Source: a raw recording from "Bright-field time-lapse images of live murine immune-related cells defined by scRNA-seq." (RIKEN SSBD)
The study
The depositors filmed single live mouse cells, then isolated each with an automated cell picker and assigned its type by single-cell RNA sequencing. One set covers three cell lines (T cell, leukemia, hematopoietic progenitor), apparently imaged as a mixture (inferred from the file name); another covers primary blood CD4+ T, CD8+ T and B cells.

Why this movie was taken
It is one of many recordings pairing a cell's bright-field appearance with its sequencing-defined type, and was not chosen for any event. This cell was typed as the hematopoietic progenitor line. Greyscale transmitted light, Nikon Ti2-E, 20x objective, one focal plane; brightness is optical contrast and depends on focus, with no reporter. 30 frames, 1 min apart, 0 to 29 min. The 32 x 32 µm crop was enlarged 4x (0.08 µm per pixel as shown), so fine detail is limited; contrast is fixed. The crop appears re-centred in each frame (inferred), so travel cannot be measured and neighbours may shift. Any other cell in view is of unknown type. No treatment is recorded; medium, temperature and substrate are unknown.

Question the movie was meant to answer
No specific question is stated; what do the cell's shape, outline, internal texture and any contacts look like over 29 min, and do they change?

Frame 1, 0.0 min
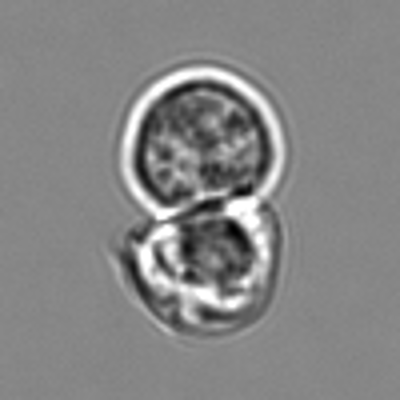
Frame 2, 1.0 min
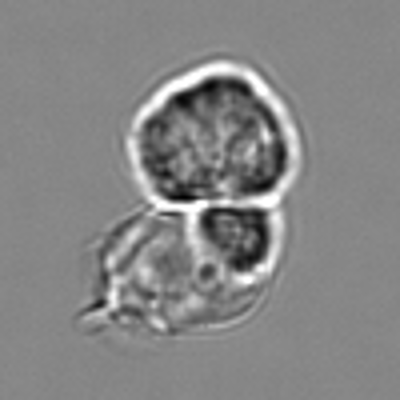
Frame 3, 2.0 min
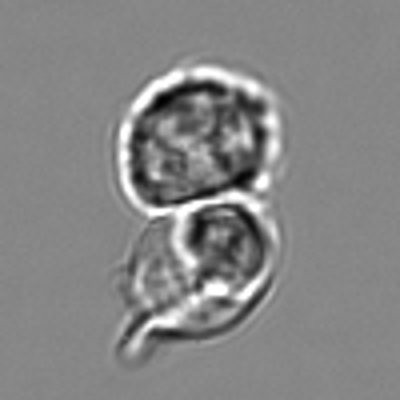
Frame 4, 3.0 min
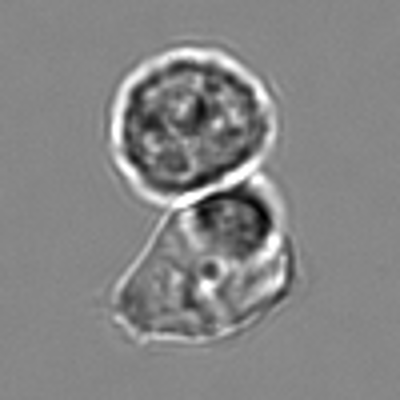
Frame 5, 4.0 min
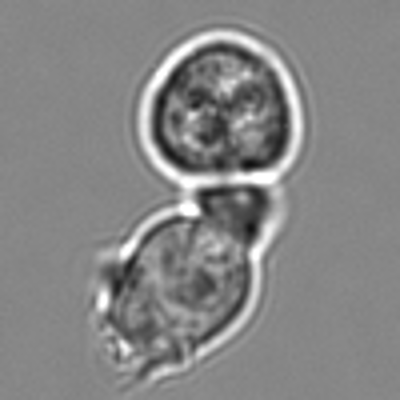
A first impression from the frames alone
The partner's cortex may cycle between round and angular about every 6 minutes. Earlier notes treat each rounding and cornering as separate. Across the whole movie they look roughly regular. Seen by eye: smooth, round, thick-rimmed phases centre near 4-6, 10-11, 16-17, 22-23 and 28-29 min. Angular or beaded phases, often thin-rimmed, fall near 1-2, 7-9, 13-15, 19-21 and 25-26 min. Inference: a slow oscillation of cortical actomyosin tension or cell volume in a cell that otherwise looks passive, or periodic pulling by its partner. Main alternative: a periodic focus or stage-temperature cycle. The motile cell often keeps a thick rim when the partner's thins (8, 13, 20, 26 min), which argues against simple defocus of both cells. Cells at different heights could still respond oppositely. Five cycles at one-minute sampling, scored with hindsight, are suggestive only.

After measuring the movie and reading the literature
Round blood-line cell roughens, then smooths, every six minutes
In one film of one pair of mouse blood-line cells, the rounder cell slowly became bumpy and then turned smooth within a minute, five times at six-minute spacing; five other films did not show this.

What could not be tested comes first. There was no other film from this plate, no faster sampling, no z-stack, no reporter and no drug, and none of five other films repeated the rhythm. The claim is therefore about one cell in one film.

A round cell sits against a crawling neighbour throughout. The first reader thought its outline alternated between round and angular about every six minutes. I traced the free outline in each frame and scored the unevenness of its bright rim. The score climbs for several minutes and falls within one frame at 4, 10, 16, 22 and 28 min (frames). A 5.9-minute period explains 66% of the variation, a fit matched by about 1.5 in 10,000 frame shuffles. Outer-rim roughness and interior texture agree at 6.0 min; they overlap with the first score and are not independent.

Several results go the other way. Only 7 of 13 scores pass a searched-period test; rim width, radius and inner-edge roughness do not. The rough peaks are uneven, at about 2, 8, 13, 21 and 26 min; only the resets are regular. One flank alone falls short. So a surface cycle is supported, a volume or rim-width cycle is not.

Could the imaging make it? The film is one focal plane, a re-centred crop enlarged fourfold, without averaging or dropped frames. Clipped bright pixels flatter the smooth phases of the rim score, but the outer outline, taken at a low threshold, cycles as well. Rolling in the focal plane was not tested. The neighbour's optics and the background have no six-minute cycle, although neighbour rim brightness correlates moderately with the score. A fault of this plate is unlikely, not closed.

Pulling by the neighbour has weak support: contact extent hints at six minutes, while elongation, area and reach do not. A stronger early hint came from my own mask.

Sampling is the largest biological uncertainty. A rhythm of 72 or 51 s would read as six minutes, perhaps with time reversed, and cortical rhythms of 60-200 s are published, although near-perfect timing over 24-34 beats would be needed.

The nearest work opened, on suspended fibroblasts, shows mostly irregular minute-scale shape changes, with contraction lost under myosin block; mast cells carry regular cortical waves. What is left as new is one blood-line example with slow roughening and abrupt smoothing. The record mentions nothing of the kind. Which cell of the pair was typed is unknown. The cause, including cortical tension or calcium, is untested.

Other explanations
1) Aliasing of a faster oscillation (within the biological 60%, perhaps a quarter of it). True periods of 72, 51, 33 or 28 s would also read as 6 min; 72 s lies in the published 60-200 s range. It could reverse the apparent slow-rise/fast-fall. Against: phase must hold over 24-34 beats or more. Test: seconds-scale sampling; cannot be run.
2) Irregular roughening that happened to fall evenly (~20%). For: uneven peaks, hindsight, five cycles. Against: p about 0.001 or less against shuffles and AR(1), which do not correct for the choice of film.
3) Instrument cycle: focus, stage or temperature (~10%). For: exact integer spacing; interior sharpness cycles too (43% at 5.8 min, p=0.016); the neighbour's rim brightness correlates with beading (r 0.31, and 0.45 one frame later) though it is not itself periodic. Against: outline corners change, background flat, five other films flat. Test: another plate-2 film; not available.
4) Periodic pulling by the neighbour (~6%). Contact extent 27% (fixed p=0.016, searched p=0.30, zero-lag r -0.17); elongation, area and reach 2%, 0%, 8%. A check's larger values (elongation 29%, p=0.006; near-contact 40%, r -0.74) used a mask including the partner's own halo and shrank with a clear gap.
5) The cell rolling, so that rough and smooth faces alternate in the single focal plane (~4%). Not tested; bumps on all sides in rough phases argue against it.

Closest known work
Nearest: PMC4275901 (opened in passages): 3T3 fibroblasts held in suspension show slow irregular minute-scale shape fluctuations; myosin block prevented contraction; one cell contracts periodically. It cites Salbreux et al. 2007, "Shape oscillations of non-adhering fibroblast cells" (not opened). Same: rounded non-spread cell. Differs: fibroblast, bead-held, mostly irregular.
PMC8982894 (opened in passages): cell-autonomous periodic cortical waves in mouse embryo cells, 150 falling to 80 s; cites pulses at 60-200 s. Differs: faster, travelling, embryo cells.
PMC13281794 (opened in passages): regular Cdc42 waves in RBL mast cells. Differs: fluorescence at an attached base; no outline cycle in the passages read.
PMC4328143 (abstract only): stochastic one-way switch to stable-bleb shape.
Left as new: one blood-line example of slow roughening and one-frame smoothing at an apparent 6 min.

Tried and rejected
Rim width and fitted radius: no period. Whole-pair measures: only solidity hints at it (21%, fixed p=0.046, searched p=0.56). Coupling to the motile cell: the strong values in a check came from a mask with the partner's halo; with a gap the zero-lag correlation fell to -0.10 and -0.17. Travelling wave: no evident diagonal in the angle-time map, but 1-min sampling cannot exclude one. Tracing missed outer corners at 9 and 15 min, understating roughness there. The black dot at 16 min is probably a pixel defect. The first-pass script failed.

